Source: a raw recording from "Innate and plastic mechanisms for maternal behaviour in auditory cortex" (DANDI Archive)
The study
Virgin female mice can learn to retrieve isolated pups while co-housed with a mother and litter. The authors imaged calcium in excitatory or inhibitory neurons of female auditory cortex during pure tones, recorded pup calls and calls morphed in tempo, to ask how much cortical sensitivity to pup calls is innate and how pup experience and oxytocin shape it.

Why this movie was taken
It is one of many recordings collected to measure responses to sounds; this one used pure tones in half-octave steps. The animal is a pup-experienced (co-housed) C57BL/6 virgin female, right auditory cortex, in vivo. Two-photon imaging of a calcium indicator (type not recorded) in excitatory neurons; a cell brightens as calcium rises with firing. One grey panel, about 0.26 s per frame, 0 to 58.11 s, cut from raw frames 1439-1672 of 1810. Sound times and scale are not stored. A centred running mean of 7 frames (1.8 s) and 1.3 px smoothing blur fast events; flickering grain is photon noise. Contrast is fixed; motion and bleaching are uncorrected; the view may be rotated or mirrored. The excerpt was not chosen for its content and may be uneventful.

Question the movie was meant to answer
Do excitatory neurons in this field change brightness during the tone session, and if so which ones, when and for how long?

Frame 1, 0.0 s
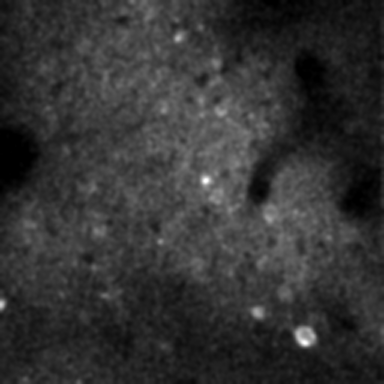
Excitatory neurons of the auditory cortex sit here in a mesh of their own and their neighbours' dendrites and axons, and the indicator in that neuropil gives the diffuse, grainy glow between cell bodies. Blood vessels carry no indicator, so they and their shadows probably account for the large dark gaps; the small dark spots are probably unlabelled somata or capillaries. Sound reaches these neurons from the auditory thalamus and through local recurrent synapses. When a neuron spikes, voltage-gated channels admit calcium, and the indicator brightens within a fraction of a second, then fades over roughly a second as calcium is cleared. In other work, individual neurons prefer particular tone frequencies, respond sparsely and vary from trial to trial, so the tones should recruit scattered cells rather than the whole field.

At the start most somata barely rise above the neuropil, which fits low firing. The brightest soma is a ring with a dimmer centre, as expected when the indicator is kept out of the nucleus. A smaller neighbour and a compact spot near mid-field also stand out; the spot could be a soma cap or a process cut across. One frame cannot separate ongoing firing from high resting calcium or heavy indicator expression, so only later changes will show which cells are active.

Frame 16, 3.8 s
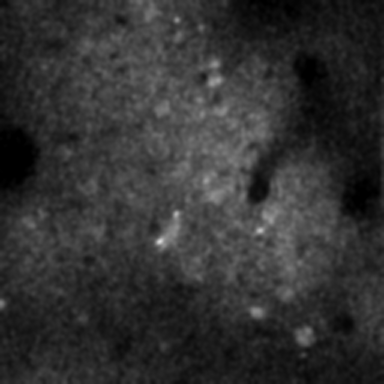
The brightest soma is probably clearing calcium after firing that began before the excerpt: it dims steadily over nearly four seconds, longer than one brief spike response would usually last. That argues against heavy expression alone. Its cytoplasmic ring and dimmer centre fall together, so the ring loses contrast as calcium is cleared, without any sign that the plane has moved to the cell's cap. The compact mid-field spot fades faster, within about two seconds, whereas the left-edge cell first brightens until about 1.3 s and then fades.

Meanwhile other neurites or somata light up. An elongated profile, perhaps a tilted dendrite or the edge of a soma, brightens from one end by 1.3 s, weakens briefly and is strongest at 3.8 s, and a small spot appears below the blunt end of the vessel. Vessel edges and neuropil texture hold still while these structures come and go at different times, so staggered activity explains them better than a slip in depth.

The soma beside the small dark gap in the upper middle brightens only in the last second, another candidate for real firing. No tone can be assigned.

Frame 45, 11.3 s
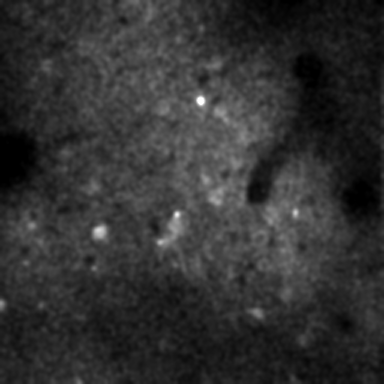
Several sites probably fire in turn in this interval. Below the vessel's blunt end, a ring-shaped soma rises from about 7.5 s, peaks near 9 s and is faint again by 11.3 s, a complete small transient; the earlier small spot was probably its rim. Two puncta beside the vessel brighten with it, as neurites of the same cell or of partners sharing its input might.

Two stronger events follow. A soma left of the elongated profile is hardly distinguishable from neuropil at 8.7 s, then bright at 10.0 s and strongest near 11 s, as expected when a burst of spikes loads it with calcium. A compact spot in the upper middle, too small for a whole soma and so perhaps a dendrite cut across, glows faintly on and off from 5.1 s, then climbs steeply to 11.3 s. Vessels and neuropil texture hold their places, which favours local activity.

The upper-middle soma beside the dark gap has already faded by 5.1 s, consistent with a brief response. The elongated profile peaks near 5 s and weakens until 10.0 s before brightening again, and the initially brightest soma sinks nearly into the background. Recruitment stays sparse and staggered, and no tone can be assigned.

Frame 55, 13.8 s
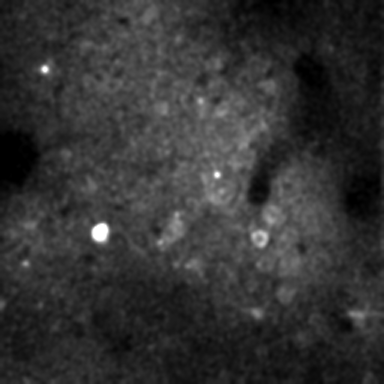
A scattered group of excitatory neurons and neurites is probably recruited almost together near 12.5 s. Within about half a second the left soma surges, a soma below the vessel brightens as a ring around its dark nucleus, compact spots appear at upper left and mid-field, and a thin process lights up at lower right. The vessels, the dark spots and the surrounding neuropil texture keep their outlines, so this is not what a slip to another depth would look like. Shared input, such as a sound, a burst of local recurrence or a change in arousal, could synchronise them; no tone can be assigned.

The left soma gives the strongest signal: it dims until about 12.0 s, as if a first burst had ended, then climbs to saturation by 13.1 s and stays there, the best candidate for a renewed burst. A punctum below the elongated profile rises slightly earlier than the rest.

Other sites were already active and are now clearing calcium: the upper-middle spot fades from about 12 s, and the elongated profile loses its bright ends, so that it looks more rounded although its middle barely changes.

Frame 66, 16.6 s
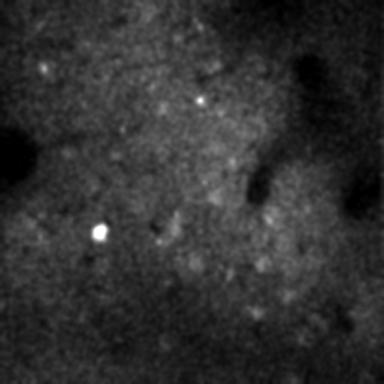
The group recruited near 12.5 s is probably clearing its calcium, each member at its own pace. The mid-field spot falls to half by about 14.8 s and is gone by 15.4 s, the ring-shaped soma below the vessel sinks almost into the neuropil by 16.1 s, the lower-right process fades over a similar time, and the upper-left spot falls more slowly and remains visible at 16.6 s. Such different decays, while vessels and neuropil texture stay unchanged, fit calcium extrusion after spiking better than tissue returning to an earlier depth, which would remove structures together.

The upper-middle spot is the exception: it begins to brighten again after about 15 s and is bright by 16.6 s, as expected from a second bout of activity in the same neurite or soma cap. The elongated profile keeps dimming.

The left soma stays saturated throughout, so its calcium remains high. Its saturated area and its dimmer margin grow until about 14.3 s and then shrink steadily, so its spiking has probably slowed and clearance has begun, although clipping hides the true peak.

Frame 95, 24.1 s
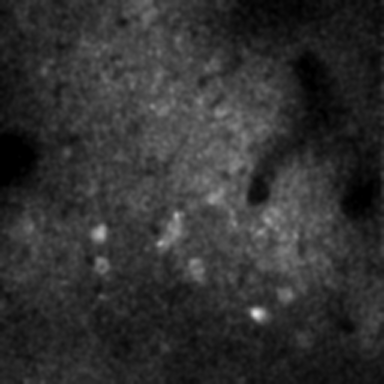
At least three neurons probably fire together between 17.9 and 19.2 s. Two neighbouring somata at lower right, both already faintly visible, brighten together: one saturates, while the other shows a cytoplasmic ring with a thin neurite running outward beside it. At the same time the left soma, whose saturated area had been shrinking, grows bright again to a second peak near 20 s, so its long signal is apparently at least two bursts. A shared input could explain the joint onset, though no tone can be assigned.

The neurite rises and fades with its ring-shaped soma, which suggests it carries that cell's own calcium signal. The ring dims by 21.5 s, but its neighbour stays bright and only fades clearly by 24.1 s, so it either fired longer or started with more calcium. The left soma leaves saturation just after 21.5 s, as if spiking has stopped.

The elongated profile dims at 19.2 to 20.5 s and then returns, and the upper-middle spot fades; the tissue shifts too little here to explain either. Just below the left soma, a ring-shaped soma emerges by 24.1 s. The soma below the elongated profile peaks near 22 s, then dims, probably a weaker burst.

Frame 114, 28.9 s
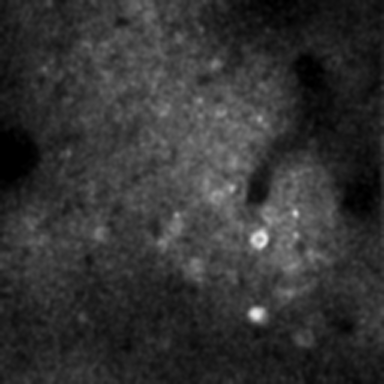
The field quietens for about four seconds, then at least two neurons probably fire almost together. Until 28.2 s, the saturated lower-right soma dims steadily, as if its burst had ended and calcium were being cleared. The left soma fades almost to neuropil level, and the ring just beneath it, strongest near 24.6 s, disappears.

By 28.9 s a soma below the vessel's blunt end, hardly distinguishable 0.7 s earlier, stands out as a bright cytoplasmic ring around its dark nucleus, and the lower-right soma brightens again. Four puncta near the vessel light up within the same fraction of a second, and the neuropil begins to brighten, most strongly around these cells, where diffuse patches and an oblique streak probably belong to their dendrites or to neighbouring axons. The vessel end and the texture elsewhere barely change, so a shared input, such as a sound, local recurrent activity or a change in arousal, is more plausible than movement. Averaging blurs the exact onset, and no tone can be assigned. The initially brightest soma shows only a faint ring.

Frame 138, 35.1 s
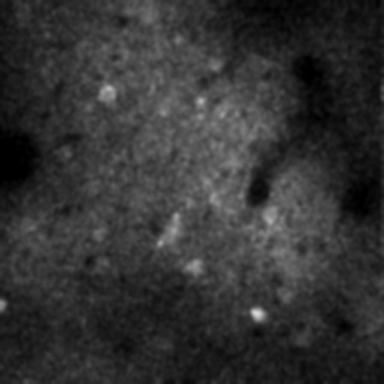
The soma below the vessel's blunt end probably completes one strong burst and recovery. It saturates by about 29.2 s, its nuclear centre lost to clipping, shows a ring again by 31.5 s, then dims steadily and is almost gone by 35.1 s. A smooth decline over about four seconds, with the vessel beside it unchanged, fits calcium clearance after spiking stops. The lower-right soma also peaks near 30 to 31 s but fades more slowly, so cells differ in clearance or in how long they keep firing.

The elongated profile and the soma below it brighten up to about a second after the first cells; the profile peaks near 32 s, so the co-activation seen at 28.9 s probably spread, through shared input or local recurrence. Puncta beside the burst soma flash with it but nearly vanish by 31.5 s, while another punctum closer to it lights up only from 31 to 34 s. Dendritic transients decay faster than somatic ones in other cortex (PMC6974354), which could explain the brief flashes.

By 35.1 s a ring-shaped soma at upper left, undetectable at 34.0 s, appears alone, probably beginning to fire. No tone can be assigned.

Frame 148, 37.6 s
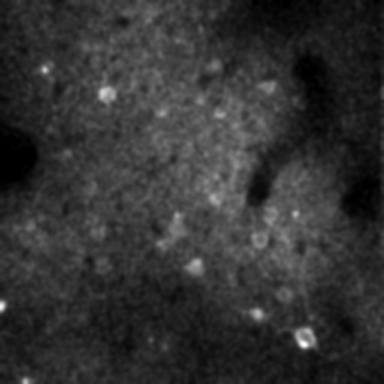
The upper-left neuron probably fires a short burst, followed by wider recruitment. Its ring fills to near saturation by 35.6 s, with fine processes visible below it, stays bright through 37.1 s and begins to dim by 37.6 s, as if spiking has slowed and calcium is being cleared. It rises first; the neuropil across the field then brightens by a few percent near 35.6 s, as expected when many dendrites and axons are active at once.

At lower right, a soma barely visible at 35.8 s becomes a ring with thin neurites by 36.9 s and keeps brightening to 37.6 s. It is apparently the cell that was bright at the start, firing again. A compact upper-left spot and the ring below the vessel brighten in the same second or so, and a punctum near the vessel follows. The vessel end barely changes and each structure follows its own time course, so activity is the likelier cause, although the texture alters slightly near 36 s and a small, brief movement may contribute. The elongated profile and the neighbouring lower-right soma, bright since about 29 s, keep fading. A shared input is possible, but no tone can be assigned.

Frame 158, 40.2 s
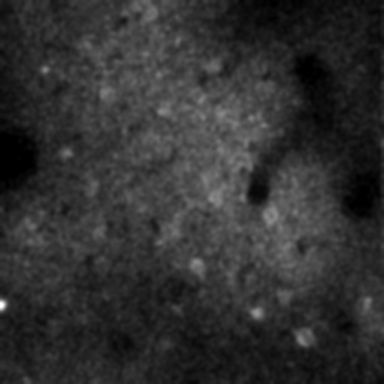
Much of the field is probably clearing calcium with little new firing. The lower-right soma gives the clearest decay: its ring holds near its peak to about 38.1 s, then dims smoothly to a weak outline by 40.2 s. Its dark nuclear centre stays visible, so spiking has probably stopped and the fade is not mainly focal. The upper-left neuron also sinks almost to neuropil level, completing a transient of about five seconds, and the compact spot near it follows.

The elongated profile and the ring below the vessel fade over the same two seconds. The vessel and neuropil texture stay recognisable, so these are probably ending transients too, although the field shifts very slightly and focus may add a little. The adjoining ring beside the vessel end persists with no clear change, probably a resting cell made visible by its cytoplasmic indicator. A faint soma emerges near the right edge, too weak to call firing. The punctum near the vessel brightens from 38.1 to 38.9 s, then disappears, about as briefly as the averaging allows, so it was probably a short neurite signal. The left-edge cell stays bright near saturation. No tone can be assigned.

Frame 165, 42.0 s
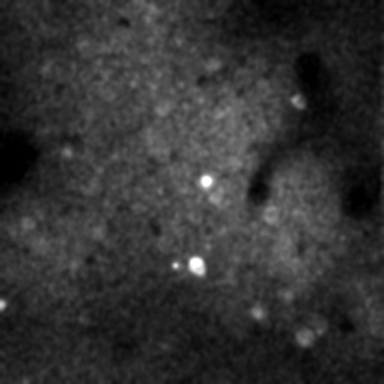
At least three sites probably fire almost together, led by a strong burst in one neuron. The lower-middle soma is already in view at 40.2 s, changes little until 41.0 s, then saturates by about 41.7 s and stays bright. Because its position and outline barely change, calcium entry during spiking explains this better than refocusing. A punctum beside it appears slightly earlier, at about 40.7 s, and could be a neurite of that cell or of another.

The compact mid-field spot rises from faint to saturation between about 40.7 and 41.2 s, at the place where a spot was fading when the excerpt began. A small soma beside the upper-right vessel brightens from 40.4 s and peaks near 41.7 s. The vessel outlines and neuropil texture do not change with these rises, so shared input or local recurrence is more plausible than movement. Meanwhile the elongated profile is nearly lost in the neuropil, which fits a quiet period for it. Averaging blurs the exact order, and no tone can be assigned.

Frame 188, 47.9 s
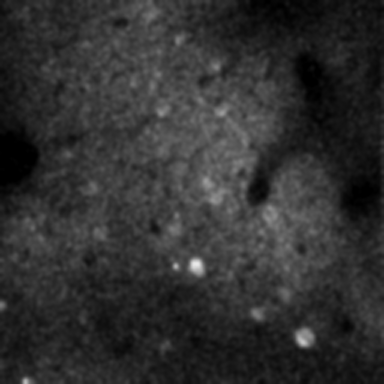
The neurons recruited near 41.5 s return toward rest only after a second round of firing near 44 s. The lower-middle soma dips at about 43.8 s and then climbs back to a second peak near 45.5 s, so its long bright period is apparently at least two bursts; it leaves saturation by about 47.5 s and dims without changing outline, as calcium is cleared. The mid-field spot does not refire: it shrinks and fades smoothly from about 43 s to near neuropil level by 46.8 s.

Other cells join the second round. A lower-right soma, a faint ring until 44.0 s, brightens in its cytoplasm by 45.1 s, peaks near 45.8 s and then begins to fade, most simply a fresh burst. The elongated profile reappears in its usual place as two bright ends joined by a dim band, peaks near 45.7 s and mostly fades by 47.9 s, as a dendritic segment or tilted cell would during a brief calcium signal. Vessels and neuropil texture hold still, so these joint rises suggest shared input or local recurrence. No tone can be assigned.

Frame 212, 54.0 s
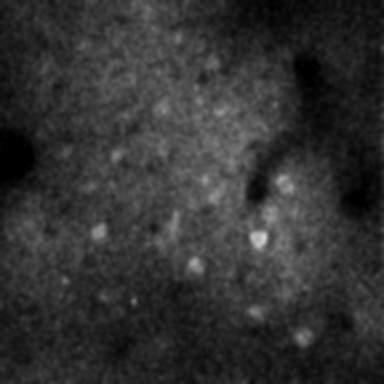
At least two widely separated neurons probably fire almost together between 48.4 and 49.9 s. The left soma, faint at 47.9 s, saturates by 49.9 s, while the cell below the vessel's blunt end appears as a cytoplasmic ring at 48.9 s and peaks about a second later. These are apparently the cells that fired together near 13 s, now recruited together again; the upper-left compact spot joins them as it did then. Repeated co-activation makes shared input plausible, though no tone can be assigned. The left cell fades from about 51 s, but the ring cell levels off and stays bright to 54.0 s, suggesting longer or renewed spiking.

A second, smaller wave follows: two compact structures, one with a short tail like a neurite, brighten from about 50.5 s, peak near 52 s and fade by 54.0 s, and the lower-middle soma brightens slightly with them. The field is steady then, so brief activity fits better than refocusing. The lower-right soma dims, probably clearing calcium.

From about 53 s the tissue begins to move. The elongated profile returns as a thin process and a ring-shaped soma emerges beside the vessel at 54.0 s, so either could reflect firing or refocusing.

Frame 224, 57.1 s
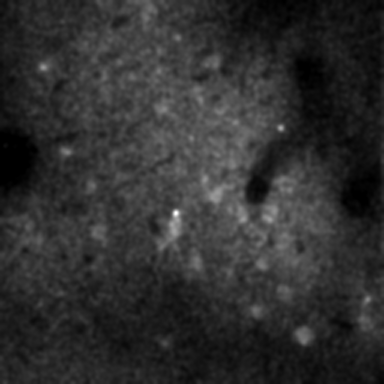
The tissue moves more here than anywhere earlier in the excerpt, while the neuron beside the vessel probably fires a short burst. Between about 53 and 55.5 s the whole field slides by a small fraction of a soma width and the plane changes: a thin dark line, probably a capillary, sharpens in mid-field, the vessel end changes outline, and the elongated profile broadens and shows fine branches beneath it, suggesting a cell with its dendrites.

The soma beside the vessel, just visible at 54.0 s, brightens sharply by 54.5 s, is near saturation at 55.0 to 55.6 s, then falls steeply to a weak ring by 57.1 s. Its emergence coincides with the movement, so refocusing may have helped, but it fades while the field stays near its new position, as calcium clearance would produce. The cell below the vessel's blunt end dims quickly to a faint ring, from clearance, refocusing or both.

Two puncta, in the upper middle and along the vessel, rise from 54.5 s and peak near 55.6 to 56.1 s; they could be neurites active with that neuron, with the same ambiguity. The profile's tip saturates by about 56.5 s, from local calcium or focus. No tone can be assigned.

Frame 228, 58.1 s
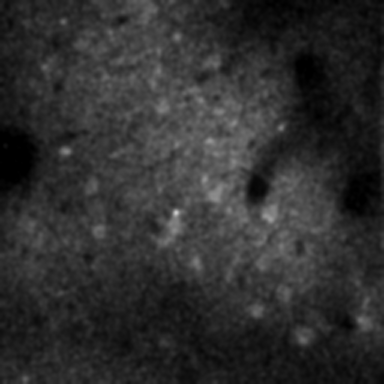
No neuron clearly starts a new burst in this last second; the field is probably finishing calcium clearance, and the neuropil glow falls slightly too. The weak ring beside the vessel sinks into the neuropil, completing a transient of about four seconds, and the lower-right soma dims in place. The puncta at upper left and along the vessel fade too.

The tissue has not returned to its earlier position, and a small change in depth probably continues: the capillary loses its sharp outline, the elongated profile's fine branches blur and a dark side branch appears beside the vessel. The profile's tip dims. The soma at the vessel's blunt end looks more filled and the right-edge soma more compact as its neurite fades, more likely refocusing than firing.

Across the excerpt, a sparse subset of excitatory neurons probably fired. Single somatic transients lasted roughly three to nine seconds, and repeated bursts kept the left and lower-middle somata raised for about 14 s or more; several cells rose nearly together, more than once. Without sound times, these could be tone responses, spontaneous activity or activity tied to the animal's own movements.

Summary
Excitatory neurons of auditory cortex receive thalamic and recurrent synaptic input. Spikes admit calcium, which the indicator reports, and cells dim as calcium is cleared. Here a sparse, changing subset probably fired while most somata stayed near neuropil level.

The brightest lower-right soma faded over the first several seconds. The left soma brightened by 10 s, surged near 12.5 s together with several scattered sites, fired again with two lower-right neurons at 18 to 19 s, and left saturation near 21.8 s. Near 29 s the cell below the vessel's blunt end, a lower-right soma, several puncta and the surrounding neuropil rose together. An upper-left neuron fired at 35 to 37 s, followed by a field-wide neuropil rise of a few percent and renewed firing of the initially bright cell. The lower-middle soma burst near 41 and again near 44 s. The left and vessel-end cells recurred together near 49 s, and a cell beside the vessel peaked at 55 s.

Vessels and neuropil texture stayed nearly still until about 53 s, apart from a slight change near 36 s. The one clear tissue shift, at 53 to 55.5 s, revealed or hid structures near the end.

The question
The movie answers this partly. Excitatory neurons do change brightness: the left soma is saturated at 13.1 to 21.8 s and near 50 s but faint at 0, 35.1 and 58.1 s; the upper-left ring is bright only at 35 to 38 s; and the lower-middle soma is bright from 41 to 48 s, with weaker rises near 22, 31 and 52 s. Because neighbours and vessels hold position, firing is the likeliest cause. Single somatic transients last roughly three to nine seconds, and repeated bursts keep the left and lower-middle somata raised for about 14 s or more, though averaging stretches events and clipping hides peaks. The elongated profile and puncta also change without tissue movement for most of the excerpt, so they are probably active neurites or cell edges; only changes after 53 s remain ambiguous. Without sound times, the movie cannot show whether any change was a tone response.

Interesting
1. The left soma stayed saturated for almost nine seconds because it apparently fired at least twice, near 12.5 and 18.5 s; the lower-middle soma did the same near 41 and 44 s. Long signals here may be repeated bursts with incomplete clearance between them. Confidence is fairly high in the second rises, moderate in their being separate bursts. Unclipped traces and simultaneous cell-attached recording would test this.

2. Scattered cells and neurites rose together near 12.5, 29, 41 and 49 s, with the field still. Near 29 s nine of 26 sites rose within about a second, more than when their timings were shuffled, although several sites may belong to one cell. The left and vessel-end cells were paired both near 12.5 and 49 s. Sound, local recurrence or arousal could recruit them. In other mice, brief whisker movements and twitches, some set off by tones, are represented in a subset of auditory cortical neurons (PMC13326863). Confidence in synchrony is moderate, in its cause low. Sound times with whisker and pupil records would separate these.

3. Puncta near the vessel-end soma flashed near 29 to 30 s and nearly vanished by 31.5 s, while the soma stayed bright for seconds. Two of them also rose with a smaller transient of that soma near 8 s, so they may be its neurites. In visual cortex, somatic calcium signals rise and decay more slowly than dendritic ones (PMC6974354). Confidence is low to moderate. Fast volumetric imaging with sparse labelling would trace them.

